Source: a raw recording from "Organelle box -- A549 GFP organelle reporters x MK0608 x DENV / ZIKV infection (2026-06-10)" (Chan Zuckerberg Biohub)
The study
Live human A549 lung adenocarcinoma cells carry one GFP organelle marker and one mCherry virus reporter. Wells are uninfected or infected with dengue or Zika virus, with MK-0608 (an inhibitor of viral genome replication) or DMSO vehicle.

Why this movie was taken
It is one of 16 fields of Zika virus with 30 µM MK-0608; the collection allows comparison with Zika plus DMSO and uninfected wells with either treatment. Fields may overlap and are not independent replicates. Top left: GFP-SEC61B (endoplasmic reticulum), maximum projection, perhaps not the cells' whole depth. Top right: label-free phase, one plane. Bottom left: mCherry pAL17, a Zika translocation sensor; from general knowledge, not the record, such sensors are ER-anchored and move into the nucleus when cut by viral protease. Bottom right: merge, GFP green, mCherry magenta. Four frames at 0, 6, 12 and 18 h after the first; filming began a few hours after virus addition, dose not given. 0.352 µm per pixel, fixed contrast, gamma 0.7; bright parts can saturate. No bleaching, drift or focus correction. Cells can move, divide or detach unseen between frames. The field was not chosen for what it shows.

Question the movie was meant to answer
With virus and inhibitor both present, where is the sensor signal in the cells, and do it, the ER marker or the cells change over 18 h?

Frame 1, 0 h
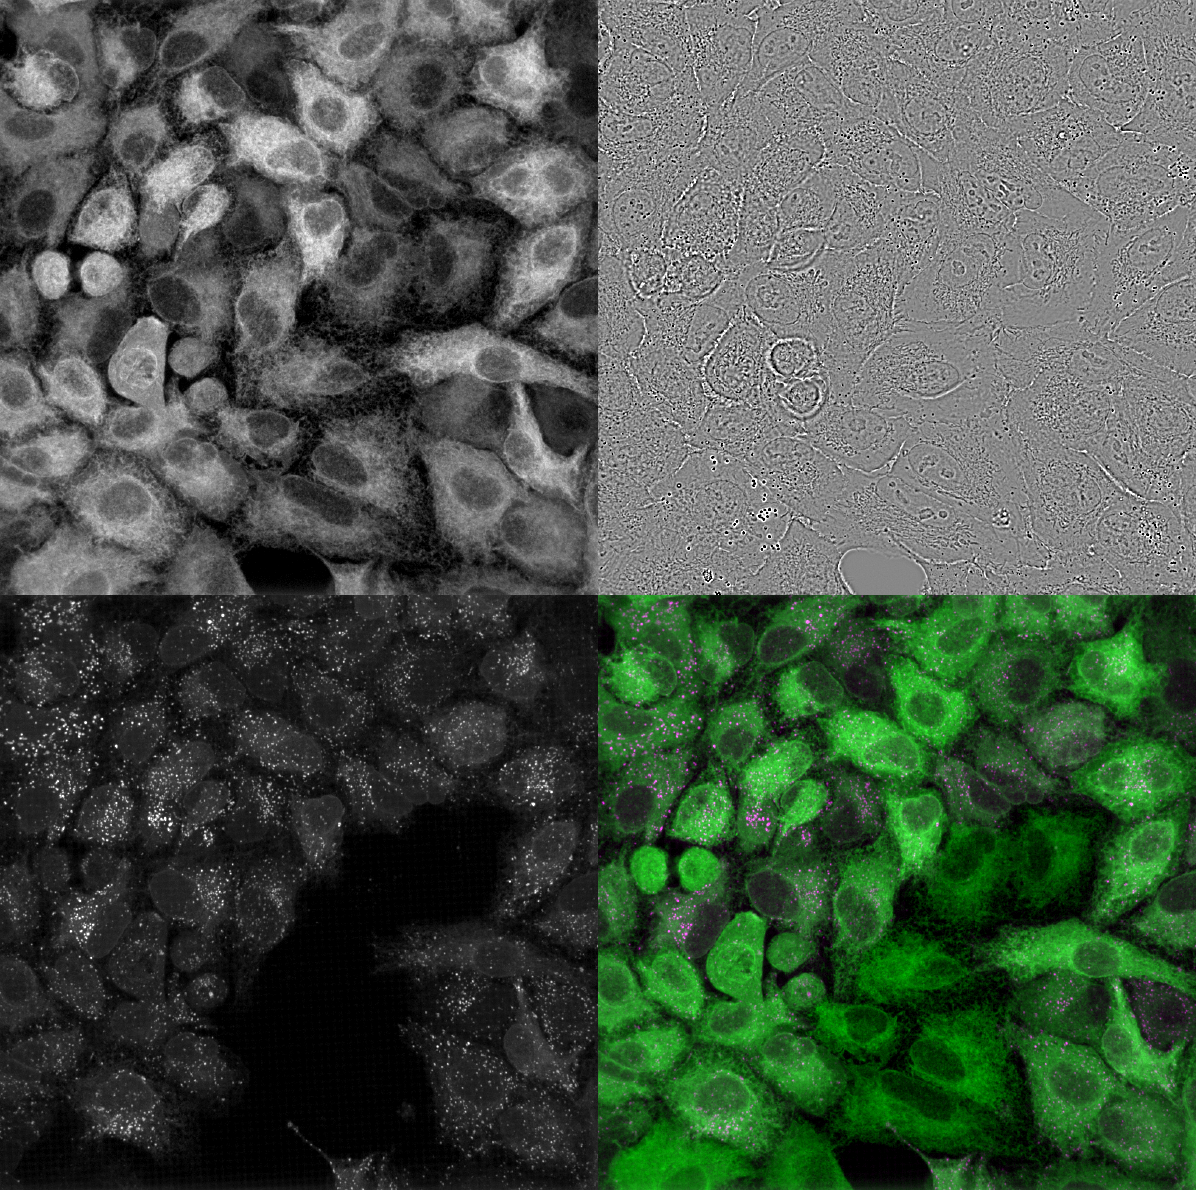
Zika virus remodels the ER to replicate: its RNA is translated there into a polyprotein, which NS2B-3 protease and host enzymes cut, and the polymerase NS5 copies the genome on ER membranes. MK-0608, a nucleoside analogue, should stop that copying, leaving only incoming genomes to make a little protease. The sensor asks whether enough protease accumulates to release mCherry into the nucleus, while SEC61B, a subunit of the ER translocon, reports ER shape.

At this first time point the A549 layer is nearly confluent and looks healthy. SEC61B marks a nuclear envelope rim, dense perinuclear ER and a lacy periphery, at levels that differ from cell to cell. Two pairs of small, rounded cells are probably recent daughters, though rounding from stress is possible.

The sensor gives a dim diffuse signal plus many cytoplasmic puncta, and no nucleus stands out as strongly filled, so there is no clear sign of widespread cleavage. The puncta are probably mCherry held in lysosomes or aggregates, not viral structures. A contiguous group of cells has SEC61B but almost no sensor; they are probably non-expressing relatives, and they cannot report infection. A dark nucleus there says nothing about the virus.

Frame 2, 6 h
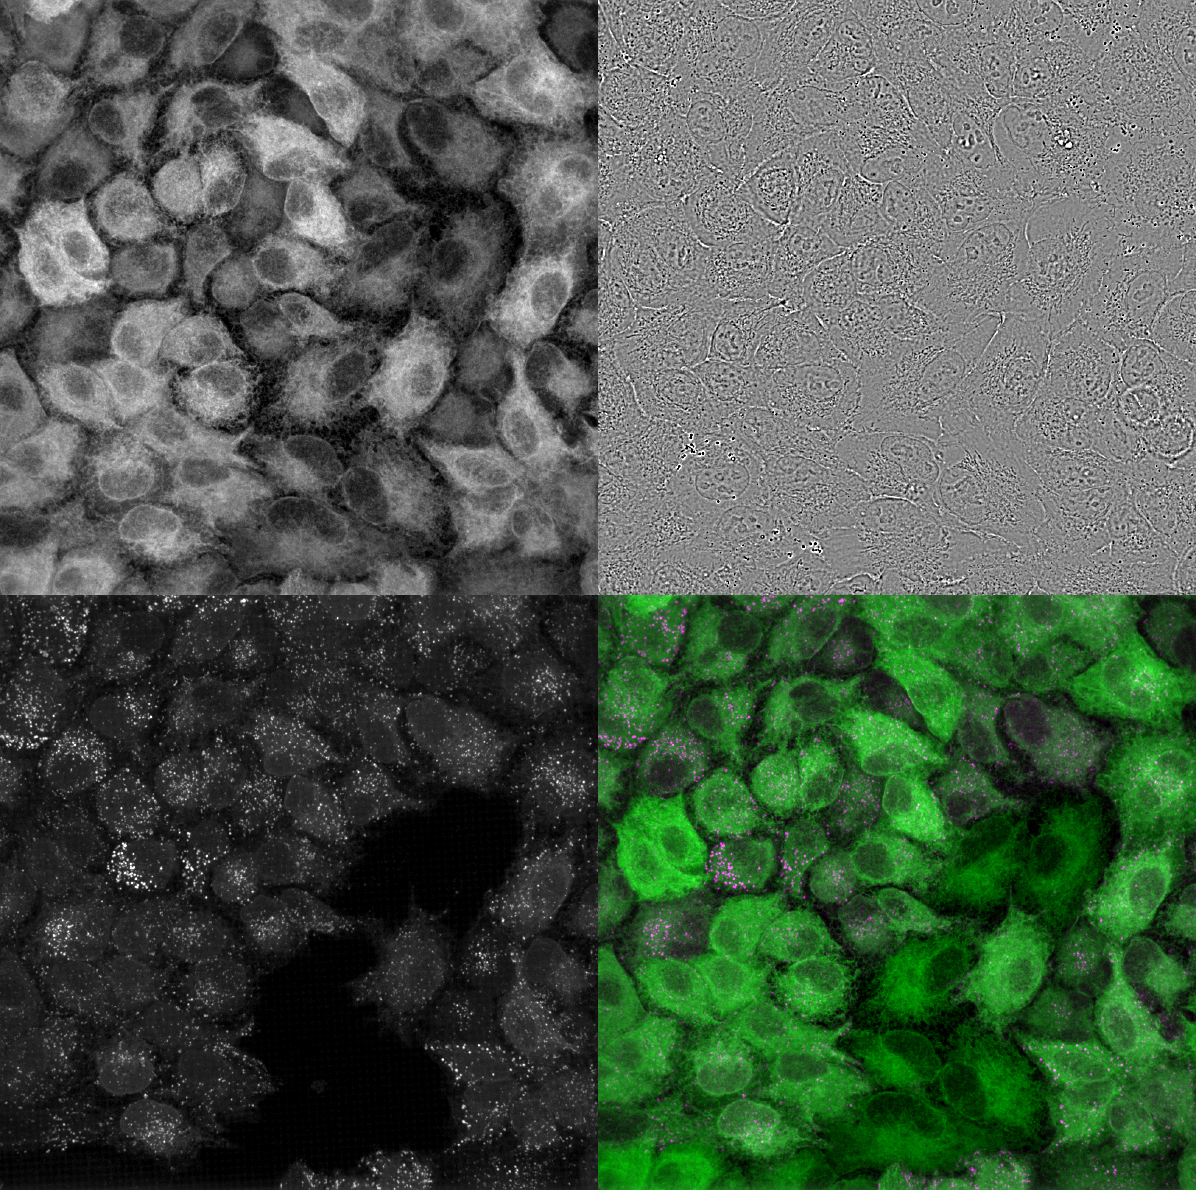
The A549 cells keep moving and dividing, with no sign that Zika protease is building up. The bright rounded pair has probably become the two SEC61B-rich cells now spread side by side nearby, which favours recent division over stress. Neighbours have closed the small cell-free gap beside the sensor-negative group. A sensor-expressing cell, probably the formerly elongated one, now sits within that group and nearly splits it in two, so its altered outline reflects migration rather than reporter gain or loss.

The sensor remains mainly in cytoplasmic puncta over a weak diffuse signal. Some nuclei show as faint discs, but they did at 0 h too, and uninfected cells have them, so this is baseline nuclear or overlying signal rather than new cleavage. SEC61B still outlines nuclear rims and a lacy periphery, without obvious widespread ER collapse or clumping.

This fits MK-0608 holding genome copying down. In two Zika fields with DMSO at this time, six to eight nuclei are already filling and many cells hold dense ER patches beside the nucleus, so the infection can be detected this early when the drug is absent. Fewer infected cells in this field remains possible, but is less likely.

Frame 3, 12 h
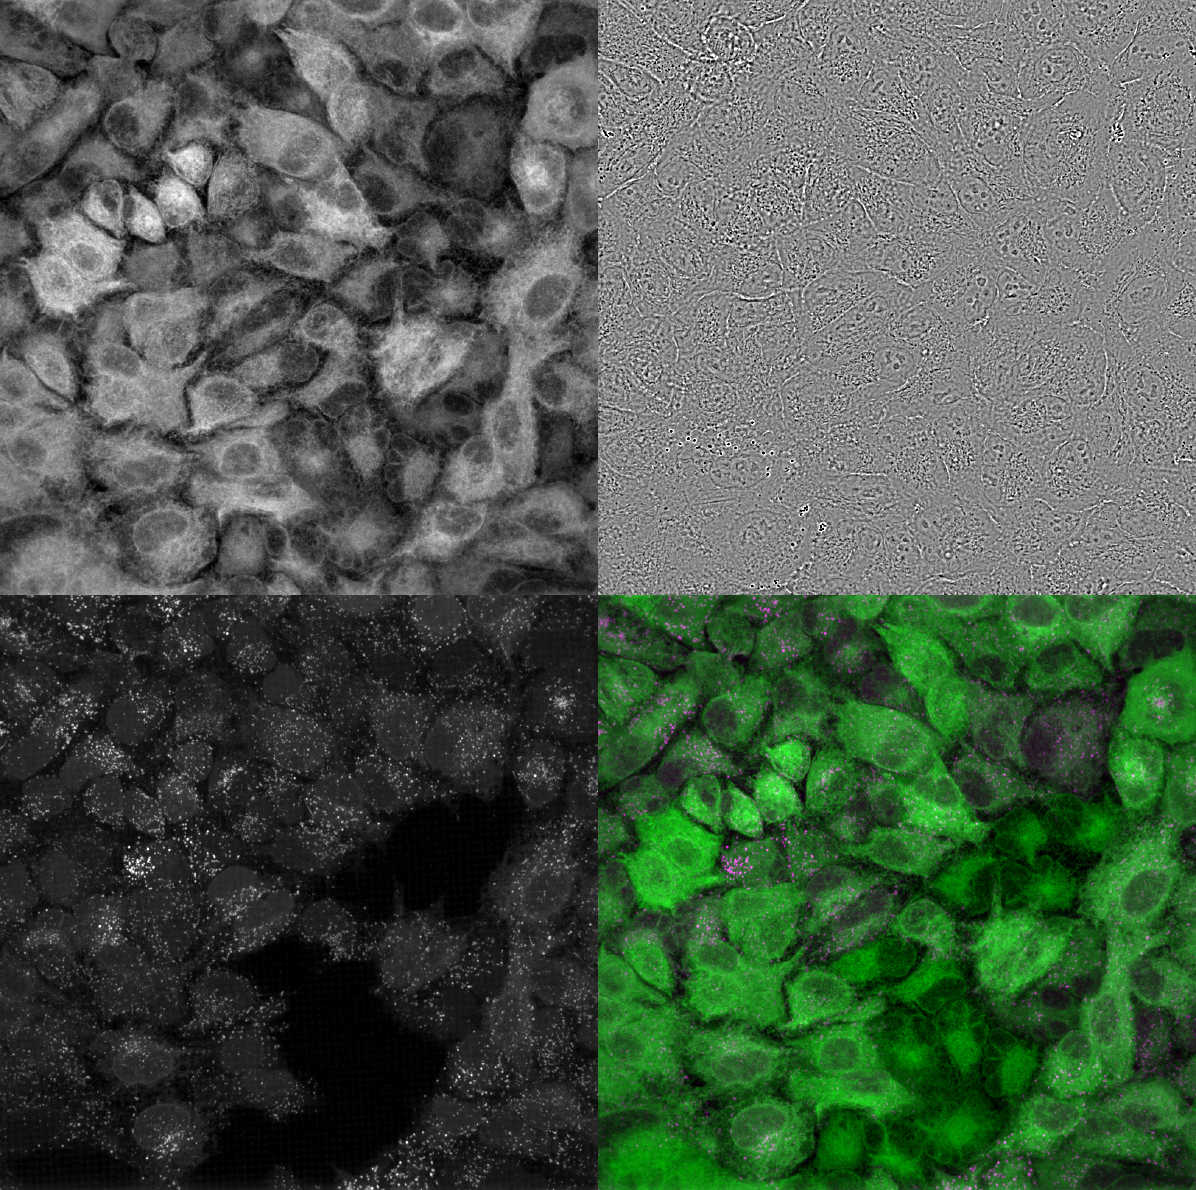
The sensor-negative A549 cells now show what is probably the first visible sign of Zika infection in this field. Several hold SEC61B in a compact central patch, and nuclei that were smooth ovals at 6 h are now scalloped, with several small lobes wrapped around that patch. In other work Zika gathers ER into perinuclear replication compartments (PMC10754076), and Zika cells without the drug have similar patches pressed into lobed nuclei. Unspread or faulty division could also pack ER and lobe nuclei, and a few small uninfected cells look alike, so this stays an inference; these cells have no sensor to settle it.

The cells are still proliferating, so neither Zika nor 30 µM MK-0608 has visibly stopped their cycle. About six large, spread sensor-negative cells have given way to about ten smaller ones, and three SEC61B-rich neighbours in the expressing layer have become four or five. Mitosis is the likeliest cause, though it fell between frames and some cells may have migrated in.

Where the sensor is present, it remains mainly in cytoplasmic puncta. A few nuclear discs look clearer but stay faint, with no convincing strong filling. Two DMSO-treated Zika fields have nearly thirty filled nuclei each by now, so protease release here is held back, although another field of this drug-treated well already has about ten.

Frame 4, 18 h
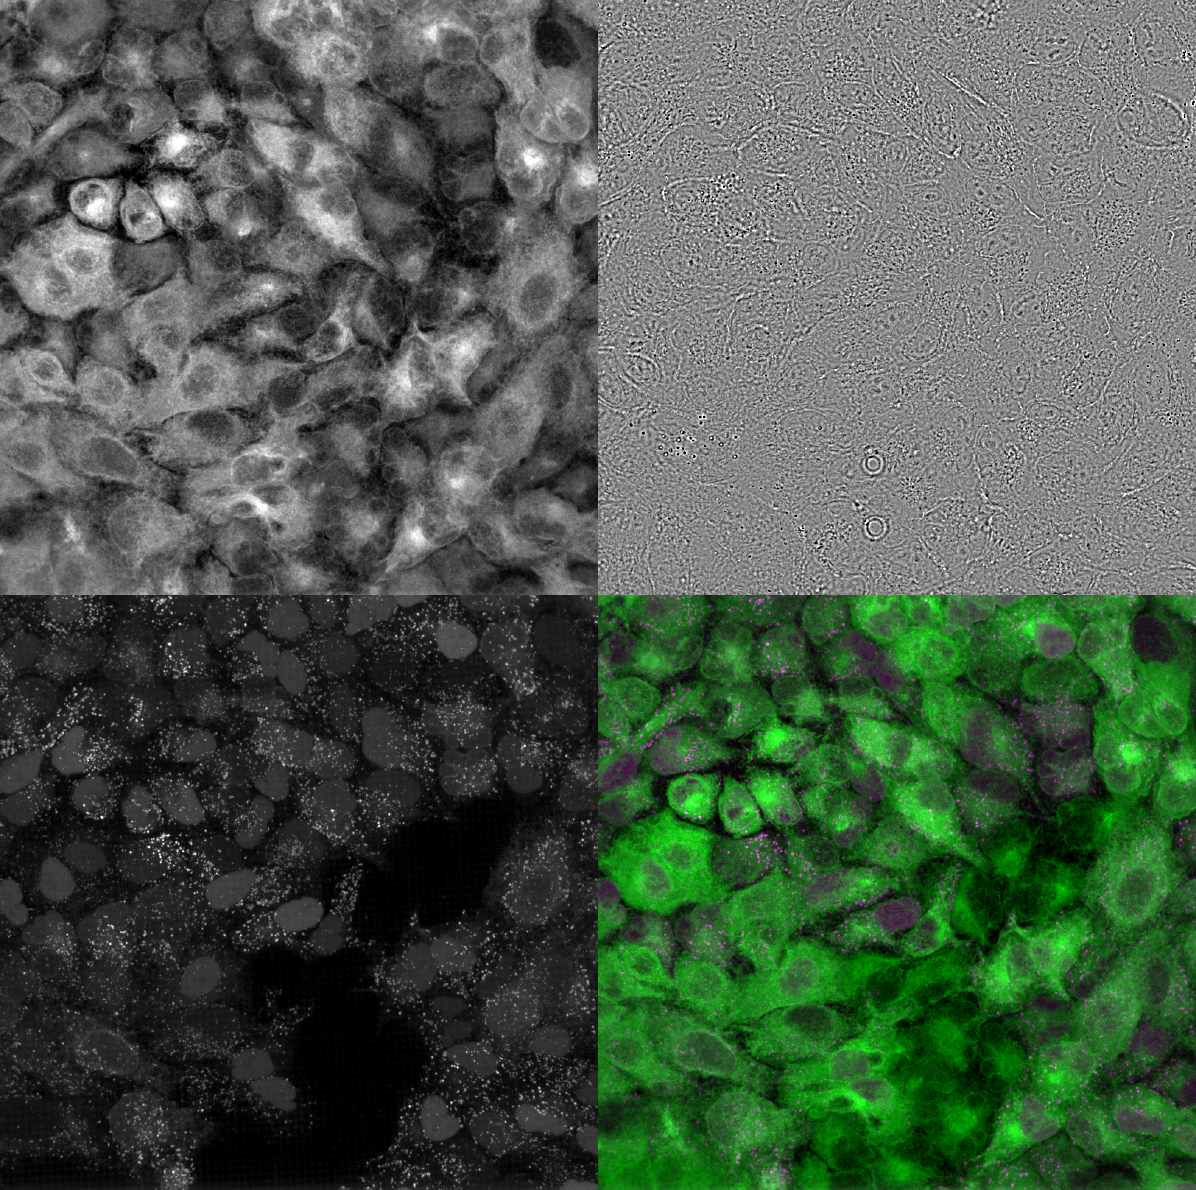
Zika protease now appears to be active in many of these cells, despite MK-0608. Sensor mCherry fills about 25 nuclei across the expressing layer as smooth ovals, typically a little over twice as bright as the cytoplasm around them, where at 12 h almost none stood out. The diffuse cytoplasmic signal is dim around these nuclei, so mCherry has probably been cut from the ER and imported rather than simply made in larger amounts. Other nuclei remain dim, and most cells keep their puncta, so release is uneven; uninfected cells have such puncta too, so they are probably a pool the protease does not reach.

SEC61B changes over the same interval: many expressing cells now gather it into a bright patch beside the nucleus. The sensor-negative cells keep their central patches and lobed nuclei, which strengthens the case that they are infected as well.

Drug, crowding or time alone do not explain this. Uninfected cells with MK-0608 or DMSO show essentially no filled nuclei at 18 h and, apart from a few small bright cells, no such ER patches. Zika with DMSO reached this number of filled nuclei by 12 h, and by 18 h its nuclei outshine their cytoplasm about six- to ninefold. MK-0608 therefore appears to delay and weaken the response, not abolish it. Leaky copying is the likeliest reason, though protease made from incoming genomes could contribute. The layer stays confluent, without obvious widespread death.

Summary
Zika RNA is translated at the ER, and the polymerase NS5 copies it on remodelled ER membranes, so protease normally builds up with replication. MK-0608 should block that copying. From 0 to 12 h the A549 cells behaved as a proliferating layer. They moved, closed a small gap and probably divided, as larger cells gave way to smaller ones. The sensor stayed mainly in cytoplasmic puncta, with faint nuclear discs from the start. By 12 h, several sensor-negative cells held compact SEC61B patches wrapped by newly scalloped nuclei, probably the first sign of infection. Between 12 and 18 h, mCherry filled about 25 nuclei and SEC61B gathered beside nuclei in many expressing cells. Infection has therefore probably progressed under the inhibitor, through protease cleavage and ER remodelling, but later and more weakly than with DMSO. The layer remained confluent without widespread visible death.

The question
At 0, 6 and 12 h the sensor is mainly punctate and cytoplasmic, with weak diffuse signal and faint nuclei. At 18 h many nuclei are clearly filled, typically a little over twice their surrounding cytoplasm, though others remain dim and puncta persist. SEC61B changes from mostly lacy to patchy beside the nucleus, first at 12 h in sensor-negative cells and more widely at 18 h.

The comparison fields point to the cause. One uninfected field with MK-0608 and one with DMSO showed no filled nuclei at 18 h and few ER patches, so drug, crowding and time are poor explanations. Two Zika fields with DMSO had filling nuclei and dense ER patches by 6 h, nearly thirty filled nuclei by 12 h, and nuclei about six- to ninefold above cytoplasm at 18 h. A second field of this drug-treated well also filled late, starting by 12 h. Thus MK-0608 delays the response by several hours and weakens it without abolishing it. In Vero cells half-inhibiting doses for this compound were about 1 to 20 µM depending on the assay (PMC4862633), so partial inhibition at 30 µM is plausible in A549 cells, although near-complete block of viral antigen at 11 µM there makes it less than expected. With one well per infected condition, uneven virus dose cannot be excluded.

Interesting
1. Compact ER patches and lobed nuclei appear in sensor-negative cells at 12 h, before patches are common among expressers. These cells may be infected earlier or more permissive, or some may be products of faulty division, since lobed nuclei also occur occasionally without virus. Confidence is moderate in infection and low in the reason for the early timing; stain NS3, dsRNA and SEC61B, with division tracking.

2. Nuclear mCherry and ER patches overlap imperfectly at 18 h: some clearly filled nuclei sit in cells without an obvious patch. Zika NS1 to NS4B proteins can cluster ER without genome copying (PMC10754076), so patches and cleavage both report viral protein and neither measures RNA copying. Their thresholds may differ, or reporter levels may set what is detectable. Confidence is moderate in the mismatch and low in its cause; use denser imaging, viral RNA staining and an uncleavable sensor.

3. The sensor-negative cells stay sharply distinct through apparent divisions, even as expressing cells move between them and split the group into two islands. This suggests inherited reporter loss or silencing and little transfer of puncta between neighbours. Confidence is moderate; sequence or PCR the reporter in sorted cells, and test re-expression with chromatin inhibitors.

